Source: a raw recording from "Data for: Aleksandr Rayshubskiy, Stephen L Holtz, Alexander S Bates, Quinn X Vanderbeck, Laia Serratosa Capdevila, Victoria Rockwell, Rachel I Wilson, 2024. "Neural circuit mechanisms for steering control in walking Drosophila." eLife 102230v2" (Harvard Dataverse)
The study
The paper concerns steering control in walking Drosophila. This part of the deposit holds 177 volumetric two-photon trials of the central complex, from four experimental and four control flies. Pump puffs, presumably of ATP, were apparently meant to activate P-EN1 neurons through the ATP-gated channel P2X2.

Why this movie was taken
It is one control trial. Labels suggest GCaMP6f (calcium indicator) in E-PG compass neurons (60D05) and a P2X2 transgene without a P-EN1 driver; the fly is presumably tethered on a ball. Top: green is channel 1 (inferred GCaMP6f, gamma 0.8); magenta is the red detector, source unknown. Bottom: green dF/F of the same field, black-red-yellow-white for 0 to 2.3; baseline is each pixel's 20th percentile. 250 frames, 0.2421 s each, cover 60.5 s. Inferred puffs: 1.4, 8.0, 17.1, 28.5, 35.8, 38.9, 40.9, 43.5 and 48.8 s; substance, dose and site are unrecorded. Each frame averages 3 volumes of 16 planes (nominal step 4 µm), so depths overlap. Smoothed, fixed contrast, no motion correction: brain movement can change dF/F. Neuropil, orientation and pixel size are unknown; walking is not shown.

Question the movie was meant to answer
In a fly without the P-EN1 driver, does the green signal change in strength or position over the trial, and is any change related to the puff times?

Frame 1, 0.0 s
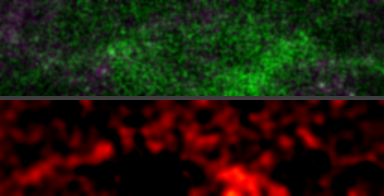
E-PG compass neurons are probably already unevenly active before any puff: GCaMP6f is brightest in one patch at the edge of the imaged neuropil, and there dF/F is also highest, at roughly 1 or more. An arm of signal running obliquely from that patch, and a fainter patch across a dim gap, are bright in raw fluorescence but mostly low in dF/F, so much of their light is resting indicator. Weaker elevations elsewhere, including a streak in dim tissue, could be noise over a low baseline.

In other work, E-PG neurons link the ellipsoid body to the protocerebral bridge, and recurrent excitation with broad inhibition holds their activity in a bump that tracks heading. P-EN1 neurons, driven by turning, push that bump around. P2X2 lets ATP open a cation channel in cells that express it, so puffing ATP onto P-EN1 cells should displace the bump. This control lacks the P-EN1 driver, so that route should be missing; puff-locked changes would suggest leaky expression, native purinergic effects or mechanical disturbance, while unlocked shifts could reflect turning.

The first inferred puff is 1.4 s away, making this a pre-puff reference. One frame cannot show whether the patch is a heading bump, and the neuropil is unidentified.

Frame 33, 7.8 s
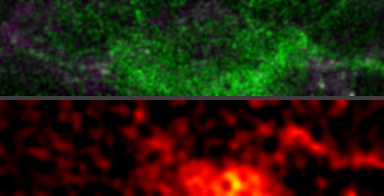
The E-PG activity patch strengthens briefly, fades, and then returns stronger without waiting for a second puff. GCaMP6f in it peaks at about 0.5 s and is already falling by 1.2 s, before the 1.4 s puff; at 1.9 s a remnant lies in the former dim gap, and by 2.7 s it is gone. At 5.1 s only a weak elevation appears in the opposite arm. Activity then re-enters mid-gap at 6.1–6.3 s, strengthens toward the original site by 6.8 s, with dF/F around 2, and has eased to roughly 1.5 by 7.8 s, when it spreads back into the gap. The two bright regions now look like arms of one arc cut by the field edge.

Since the decline began before the puff and the return precedes the 8.0 s puff, neither looks puff-driven. Probably the heading bump rotated out of the imaged part and came back, entering mid-gap and moving toward the oblique arm, or activity fell and rose at neighbouring sites. Small tissue shifts may sharpen the thin dF/F streaks along the oblique arm and lateral process, but the broad raw brightening favours a real calcium rise.

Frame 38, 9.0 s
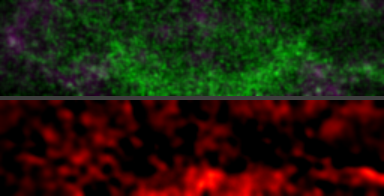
The E-PG population stays active through the second inferred puff, but its activity weakens and spreads along the arc rather than vanishing. At 7.8 s the GCaMP6f peak sits toward the oblique arm. By 8.3 s elevated dF/F reaches farther toward the opposite arm, with its strongest part in the former dim gap. The patch remains there and is clearly weaker by 9.0 s, near 1, as raw fluorescence across the two arms becomes more even.

A small heading-bump rotation with falling activity is a possible reading, though only part of the patch is in view. GCaMP6f's slow decay could leave residual signal at the old site and broaden the patch. The 8.0 s puff falls within this change, but dimming is already visible in the frame at about that time, and activity also varied between puffs, so a puff response is not established. The oblique-arm streak, which disappears by 9.0 s, fits small tissue motion, which could also contribute to the patch's retreat toward the field edge.

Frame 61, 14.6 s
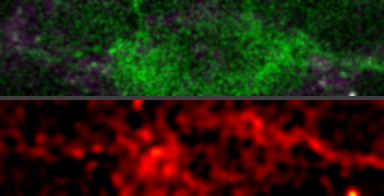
The E-PG population goes silent, surges and then hands its activity back across the gap with no inferred puff between 8.0 and 17.1 s, so these swings look intrinsic or movement-related. The gap patch is gone by 10.0 s and dF/F is low by 11.7 s. By 12.6 s GCaMP6f is strong mid-gap again, well above its 9.0 s level, and by 13.6 s its peak lies nearer the oblique arm. It then retreats: the patch weakens and its centre moves back to mid-gap at 13.8–14.3 s, and by 14.6 s a moderate elevation occupies the opposite arm while the gap is low.

A heading bump sweeping one way along a partly imaged ring and then back, probably with turning, fits these successive positions, although a fading patch overlapping a separate rising one could mimic the return. Tissue motion may contribute at 14.6 s: thin streaks edge the oblique arm and lateral process, and a new spot appears in both detectors, so it is not calcium-specific. This recurrence weakens any link between the first fading and the 1.4 s puff.

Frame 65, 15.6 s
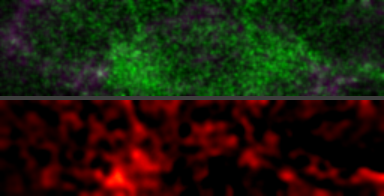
The E-PG activity in the opposite arm strengthens for about half a second, subsides, and then begins a modest second rise, still before the 17.1 s puff. GCaMP6f there is slightly stronger and broader at 14.8 s, weaker at 15.1 s and only faintly elevated at 15.3 s, before the arm brightens again at 15.6 s. The former dim gap and oblique arm show no comparable patch, so the 12.6–13.6 s surge has not returned in view.

If the opposite-arm signal was the relocated heading bump, it did not hold steady there: it may have drifted toward the unimaged part of the ring or weakened in place and recovered. A fall this quick is compatible with GCaMP6f decay after firing drops.

The 15.6 s rise is probably modest real activity, since raw fluorescence brightens through the arm's interior. Its brightest part lies at the outer margin, where tissue movement at that moment could exaggerate it by bringing brighter neuropil over dim baseline pixels. The spot seen in both detectors has gone by 15.3 s, consistent with tissue shifting or drifting debris.

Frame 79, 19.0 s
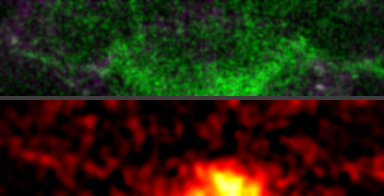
The E-PG population falls quiet and then surges again in the former dim gap, this time after a puff. The opposite-arm signal continues into the arm's interior at 16.0 s and has largely gone by 16.8 s, before the 17.1 s puff; dF/F stays low at 17.3 and 17.7 s. A weak, broad elevation spans the gap at 18.5 s, strengthens mid-gap at 18.7 s, and by 19.0 s GCaMP6f forms a compact patch nearer the oblique arm, with dF/F around 2.

That delay of over a second is long for direct ATP gating of P2X2, and a similar surge arose at 12.6 s without a puff. A heading bump re-entering mid-gap and moving toward the oblique arm, as at 12.6–13.6 s, remains the simpler reading, probably with turning. A thin process beside the opposite arm brightens while activity lies mid-gap; it may carry the same E-PG activity, although tissue is also displaced at 18.5 s. Such a localized raw brightening of the gap favours real calcium entry.

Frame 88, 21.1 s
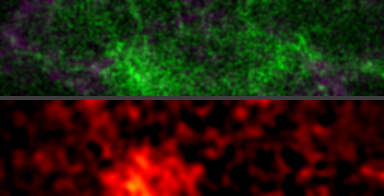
The E-PG population sustains its gap activity for more than a second, then gives it up and becomes active in the opposite arm. GCaMP6f grows there from 19.0 s, shifts slightly toward the oblique arm by 19.7 s, stays near its peak until about 20.2 s with dF/F above 2, and is still strong at 20.4 s. By 20.9 s that patch is nearly gone while a weak one appears in the opposite arm, strengthening to around 1 at 21.1 s.

The same order occurred at 13.6–14.6 s, so paired loss and gain favours a relocating heading bump over a simple fall in activity. Here the change was too quick to show whether it swept across the gap, jumped, or passed through unimaged tissue. No inferred puff falls here, and the switch comes more than 3 s after the last.

The oblique arm's tip and the lateral process brighten and fade with the patch, more than the small tissue shifts would produce, so they probably carry the same E-PG activity. E-PG neurons also send axons to the gall (PMC5440168), which such a process might be. A tissue shift at 20.9 s may sharpen the switch, but the broad opposite-arm brightening supports real calcium entry.

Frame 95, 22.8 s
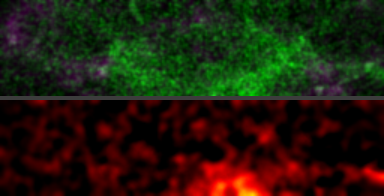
The E-PG population holds its opposite-arm activity for about half a second, lets it fade, and then becomes active again in the former dim gap near the oblique arm. GCaMP6f in the opposite arm weakens largely in place through 21.9 s and is low by 22.4 s. At 22.6 s a weak elevation runs along the field edge from that arm into the gap, and by 22.8 s a compact patch has formed there, with dF/F around 1.5.

This is the reverse of the gap-to-arm switches at 13.6–14.6 and 20.4–20.9 s. The brief link fits a heading bump travelling back through the arc, perhaps as the fly turned. Tissue also shifts toward the field edge at 22.6 s, so the edge-hugging shape does not show that the bump itself passed mostly outside the field. Averaging volumes and slow indicator decay could also make a jump look continuous. No inferred puff falls between 17.1 and 28.5 s, so this return again needs none.

The gap brightens broadly in raw fluorescence, supporting a real calcium rise.

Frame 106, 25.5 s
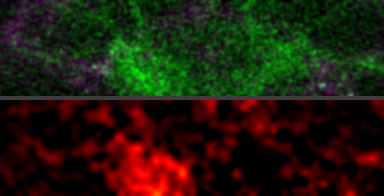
The E-PG population shifts its activity from the former dim gap into the opposite arm, this time with intermediate positions in view. GCaMP6f persists in the gap through 23.8 s, with dF/F mostly 1.2–1.8, a weaker surge than at 19.0–20.4 s. By 24.5 s the activity is broader and its peak lies nearer the opposite arm; at 25.0 s a weak band spans gap and arm, and by 25.5 s the arm holds a broad patch, with dF/F above 1, while the gap is low.

This favours a heading bump sweeping across neighbouring E-PG processes, rather than the jump left open at 21.1 s, probably as the fly turned. A fading patch overlapping a rising one could still mimic travel. Nothing here requires a puff: the last was more than 5 s before the shift and the next is at 28.5 s.

The tissue is nearly still from 23.1 to 25.5 s, so the dip at 24.3 s and partial rebound at 24.5 s are probably fluctuating activity, and the opposite arm's raw brightening is a real calcium rise.

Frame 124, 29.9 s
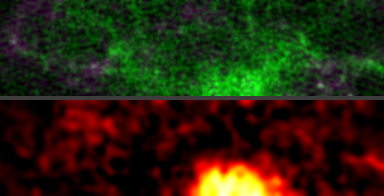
The E-PG population lets its opposite-arm activity fade, partly revives it, then falls quiet before surging from the former dim gap. GCaMP6f in that arm is still clear at 25.8 s, weakly elevated by 26.2 s and near baseline at 27.0 s. Modest rises return there at 27.7 s and at 28.4–28.9 s. No clear patch remains at 29.2 s. By 29.6 s activity appears mid-gap, and by 29.9 s a broad patch reaches toward the oblique arm, with dF/F near the top of the scale.

The surge follows the 28.5 s puff by roughly 1 s, much as at 18.5–19.0 s, so a delayed mechanical or native purinergic effect deserves consideration. The opposite arm was weakly active as the puff came and lost that activity afterwards. However, similar gap surges at 12.6 and 22.8 s needed no recent puff. A heading bump re-entering mid-gap and moving toward the oblique arm therefore remains plausible, probably with turning, though no travel from the opposite arm into the gap is visible. The strong raw brightening favours real calcium entry.

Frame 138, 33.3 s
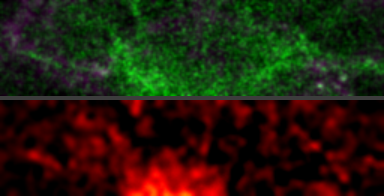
The E-PG population sustains its gap surge, edges it toward the oblique arm, then carries weaker activity back across the gap to the opposite arm. GCaMP6f is strongest at 30.1–31.1 s, with dF/F at the top of the scale, but by 31.6 s the patch is weaker. From 31.8 s a weak, broad band lies along the field edge and remains centred mid-gap for about a second. By 33.3 s a broad patch, mostly around 1, spans the opposite arm's inner part and the adjoining gap.

This resembles the 23.8–25.5 s shift and again favours a travelling heading bump, probably with turning, here slowing mid-gap, although a fading patch overlapping a rising one is not excluded. The reversal comes about 3 s after the 28.5 s puff, with none until 35.8 s.

The oblique arm's tip and its lateral process rise with the gap surge, while the thin process beyond the opposite arm rises at 32.1–33.0 s, as activity sits mid-gap. The tissue moves little during the surge, so these are probably E-PG processes sharing the bump's activity at neighbouring ring positions.

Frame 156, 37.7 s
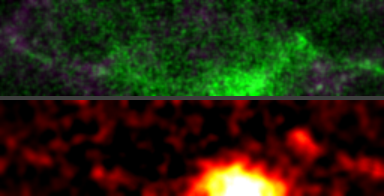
The E-PG population lets its opposite-arm activity fade unevenly, falls nearly quiet, then surges in the former dim gap near the oblique arm. GCaMP6f drops by 34.0 s, partly recovers across the opposite arm and adjoining gap at 34.7 s, and is weak and confined to that arm by 35.5 s, before the 35.8 s puff. Little remains at 36.2 s. A faint mid-gap elevation at the field edge appears from 36.4 s, and at 37.4–37.7 s a patch builds nearer the oblique arm and exceeds the dF/F scale.

This is the third puff in a row followed within about 2 s by a gap surge, so a mechanical or native purinergic effect, or leaky P2X2, deserves more weight. Gap surges without a recent puff still make coincidence possible. The mid-gap elevation suits a heading bump re-entering along the field edge, probably with turning.

The oblique arm's tip and lateral process brighten with the patch, probably sharing its activity as in earlier surges, and the gap's broad raw brightening favours real calcium entry.

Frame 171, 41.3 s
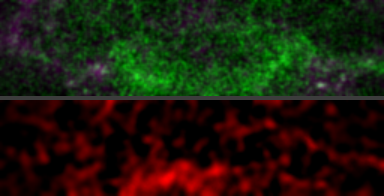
The E-PG population lets its gap activity fall to about a third of its peak, partly rebuilds it, then shifts weakly toward the opposite arm. GCaMP6f drops from above the dF/F scale at 37.9 s to a low near 39.1 s, most of the fall coming before the 38.9 s puff. The patch then regrows by roughly half, with dF/F up to 1.9 by 40.6 s, as its centre edges toward the oblique arm. By 41.3 s the gap near that arm is low, and a band just below 1 spans the opposite arm and adjoining gap.

The 38.9 s puff interrupted neither the patch nor its position. The modest regrowth afterwards could be a weak delayed effect or ordinary fluctuation, and activity already high could hide more. The relocation brackets the 40.9 s puff, so a fast mechanical or native purinergic effect is possible, but similar switches at 20.4–20.9 and 31.6–32.1 s needed none. A heading bump moving with turning still fits.

The oblique arm's tip fades with the gap while the tissue is nearly still, consistent with shared activity, and the opposite arm's raw brightening favours real calcium entry.

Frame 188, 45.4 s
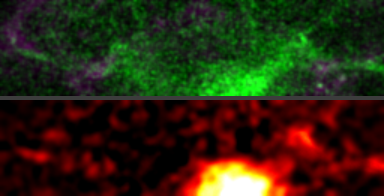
The E-PG population settles into the opposite arm for about a second, goes nearly quiet, then surges and sweeps toward the oblique arm. GCaMP6f is weaker by 42.0 s but rises in that arm at 42.3–43.0 s, to roughly 1, stays detectable to 43.5 s and is near baseline at 44.0 s. At 44.5 s a patch appears mid-gap; by 44.7 s it broadens, mostly around 1, across the opposite arm's inner part and mid-gap; by 45.4 s a much stronger one, beyond the dF/F scale, fills the gap near the oblique arm while the opposite arm is low.

That succession favours a heading bump sweeping across the arc as it strengthens, probably with turning. The gap was quiet before the 43.5 s puff, although the opposite arm was still weakly active, and the surge began about 1 s after it, as after the 17.1, 28.5 and 35.8 s puffs. A delayed mechanical, native purinergic or leaky-P2X2 effect therefore regains weight; the puff-free surges at 12.6 and 22.8 s still allow coincidence.

The process beyond the opposite arm brightens during the crossing and the oblique arm's tip as the patch arrives, probably sharing its activity; the gap's broad raw brightening favours real calcium entry.

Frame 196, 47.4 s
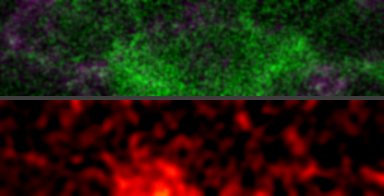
The E-PG population holds its gap surge for more than a second, then quickly gives it up and becomes active in the opposite arm. GCaMP6f stays near or beyond the top of the dF/F scale through 46.7 s as the patch narrows slightly and edges toward the oblique arm. By 47.1 s only a weak band remains, running along the field edge from gap into opposite arm, and by 47.4 s that arm holds a patch around 1 while the gap is low.

This repeats the order at 31.1–33.3 s and favours a heading bump sweeping back, probably with turning, though residual indicator overlapping a new patch could also make the band. The switch comes more than 3 s after the 43.5 s puff and before the next at 48.8 s, so it needs no puff.

The oblique arm's tip and lateral process keep rising until 46.7 s, as the patch edges their way, then fall with the gap. The tissue is almost still through that fall, so shared E-PG activity is likelier than movement, and the opposite arm's broad raw brightening supports real calcium entry.

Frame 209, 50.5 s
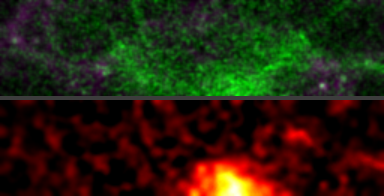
The E-PG population lets its opposite-arm activity fade over about two seconds, falls nearly quiet, then surges in the former dim gap. GCaMP6f in that arm holds along the field edge to 47.9 s, but is already weaker by 48.4 s, before the 48.8 s puff, and lacks a clear patch by 49.6 s. Small mid-gap elevations at 49.6 and 50.1 s barely exceed the noise; by 50.5 s a compact patch fills the gap toward the oblique arm, with dF/F at the top of the scale.

This surge, roughly 1.5 s after the puff, adds another to those following the 17.1, 28.5, 35.8 and 43.5 s puffs, so a delayed mechanical or native purinergic effect, or leaky P2X2, remains possible. Because gap surges recur every 4–8 s, chance alone would put about three of nine puffs within 2 s before one; five is suggestive but not decisive, and other surges had no recent puff. A heading bump re-entering view, probably with turning, still fits. The oblique arm's tip starts to rise with the gap, and the broad raw brightening supports real calcium entry.

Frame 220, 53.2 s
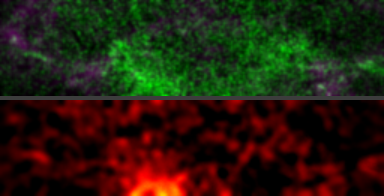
The E-PG population strengthens its gap surge, extends it along the oblique arm, then carries it back to the opposite arm. GCaMP6f saturates the dF/F scale at 51.0–51.5 s, with the patch edging toward the oblique arm. It weakens by 52.0 s as its centre starts to retreat, is only a mid-gap remnant at 52.7 s, and by 53.2 s activity of about 1.5 occupies the opposite arm's inner part while the gap is low.

This graded retreat favours a heading bump sweeping across the arc, probably with turning, though its strength dips midway, so a fading patch overlapping a new one remains possible. The return starts about 3 s after the 48.8 s puff, with none since.

The oblique arm's tip and its lateral process rise and fall with the gap, while the thin process beyond the opposite arm brightens from 52.0 to 53.0 s, as activity crosses mid-gap. That sequence, and the arm's continuous raw brightening at 51.5 s, suggest each process shares the activity of its own part of the arc; tissue movement may sharpen the streaks.

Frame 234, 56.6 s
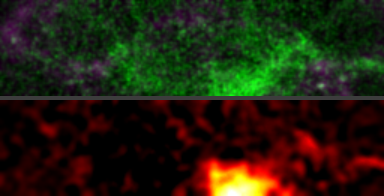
The E-PG population strengthens its opposite-arm activity, lets it fade over nearly two seconds, then hands over abruptly to the former dim gap. GCaMP6f spreads deeper into the opposite arm at 53.7 s and peaks there around 53.9 s, stronger than on any earlier visit. It has fallen by about half at 55.2–55.6 s, with the gap still low. At 55.9 s the arm is dropping further as a weak gap elevation appears; by 56.1 s a compact patch sits in the gap at the field edge, and by 56.6 s it is larger, beyond the dF/F scale and slightly nearer the oblique arm.

This surge begins about 7 s after the last inferred puff, so, like those at 12.6 and 22.8 s, it needs no recent one. That weakens the repeated 1–2 s coincidences as evidence for a puff response. Unlike several earlier surges, this one follows the opposite-arm activity without a quiet interval. A quick return of the heading bump, probably with turning, fits, but no crossing is resolved, so weakening followed by a jump also fits.

The oblique arm's tip and lateral process rise with the gap again, consistent with shared activity.

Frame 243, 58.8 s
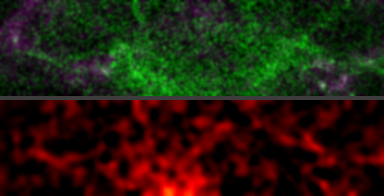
The E-PG population edges its gap surge toward the oblique arm, then carries weakening activity back to the opposite arm's inner part. GCaMP6f peaks around 56.9–57.3 s, beyond the dF/F scale, and is still strong at 57.8 s. By 58.1 s the patch is weaker and broader as its centre retreats; at 58.3 s a faint elevation, near 1, lies mid-gap, and by 58.8 s a slightly stronger patch reaches the opposite arm.

These successive positions again favour a heading bump sweeping across the arc, probably with turning, though the midway dip still allows a fading patch to overlap a rising one. The surge and return both occur 7–10 s after the last inferred puff, so the whole excursion needs no recent one.

The oblique arm's tip rises and falls with the gap. The thin process beyond the opposite arm brightens at 58.3–58.8 s, as activity crosses mid-gap and while the tissue is almost still, so it too is probably active with its part of the arc.

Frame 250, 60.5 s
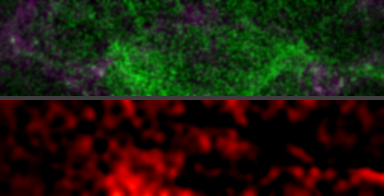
The E-PG population completes its return to the opposite arm, then lets that activity decline while the gap stays low. GCaMP6f strengthens there at 59.0 s, to roughly 1.5–1.8, and its centre lies farther from the gap than at 58.8 s. By 59.8 s it is weaker and spread deeper into the arm, and it remains near or below 1 through 60.5 s; the slight final rise is no larger than frame-to-frame flicker.

This continues the heading-bump-like sweep, probably with turning, and the decline may mean the bump left view or weakened in place. The last inferred puff was about 10 s before the arm strengthened.

Over the trial, this fly's E-PG activity clearly changed in strength and position, alternating between gap and opposite arm. Several surges followed puffs by 1–2 s, but others came without a recent one, so no consistent puff response is established. One trial without walking data cannot exclude a weak effect.

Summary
In other work, E-PG neurons keep a local bump of activity that tracks heading, and P-EN neurons shift it when the fly turns (PMC5440168). Here the E-PG population repeatedly changed both how active it was and where. GCaMP6f rose in the gap and moved toward the oblique arm in surges starting around 6.1, 12.4, 18.5, 22.8, 29.6, 37.4, 44.5, 50.5 and 55.9 s. Most started nearer mid-gap and reached their place beside the oblique arm within about a second. Activity then passed to the opposite arm, weakly at 8.2 s and clearly by 14.6, 20.9, 25.5, 33.3, 42.3, 47.4, 53.2 and 58.8 s, and usually faded before the next surge. Intermediate positions at 13.8–14.6, 24.5–25.5, 31.8–33.3, 44.5–45.4, 52.0–53.2 and 58.1–58.8 s favour a bump sweeping both ways along an arc that is only partly in view, probably with turning. Fading and regrowth at separate sites could mimic this. Tissue shifts were small and did not track the surges.

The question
Strength and position: yes, clearly. Frames at 19.0 and 33.3 s show the gap and opposite-arm states, and 47.4 s the latter again.

Relation to puffs: only partly answered. Gap surges followed five of nine puffs by about 1–1.7 s (17.1, 28.5, 35.8, 43.5 and 48.8 s), all given when the gap was quiet; chance would give about three within 2 s, so this is suggestive only. Of the puffs given during gap activity, those at 1.4, 8.0 and 40.9 s brought no new surge, and 38.9 s was followed by a modest regrowth. Surges at 6.1, 12.4, 22.8 and 55.9 s had no puff in the preceding 4 s, so none is required. No rise occurred within the first second after puffs on average, whereas in one trial with P2X2 in P-EN1 neurons all five puffs were followed by an E-PG rise within about half a second. Another control fly also tended to brighten 1.5–3 s after its later puffs, but two others showed no consistent rise, and a control trial with no logged puff showed similar swings. A delayed effect, perhaps through startled movement, is not excluded without walking data.

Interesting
First, gap surges recurred every 4–8 s, about 6 s on average. This could reflect habitual alternating turns or intrinsic circuit dynamics. I am confident of the recurrence, not the cause; ball tracking, and comparison with standing periods, would test it.

Second, the two ends of the arc differed. Gap activity was generally stronger, and the opposite arm usually faded before activity reappeared mid-gap. In other flies the E-PG bump grows with turning speed (PMC5440168), so stronger surges could mark faster turns; alternatively the bump may leave the imaged ring between visits, or truly collapse. I am moderately sure of the pattern; imaging the whole ellipsoid body or protocerebral bridge, if this is either, would separate these.

Third, the oblique arm's tip and its lateral process rose with activity beside that arm, while the process beyond the opposite arm rose when activity lay mid-gap. Both relations survive allowance for tissue movement, so I am fairly sure they are real activity. They may be E-PG axons, which in other work also reach the gall (PMC5440168); single-cell labelling would decide.

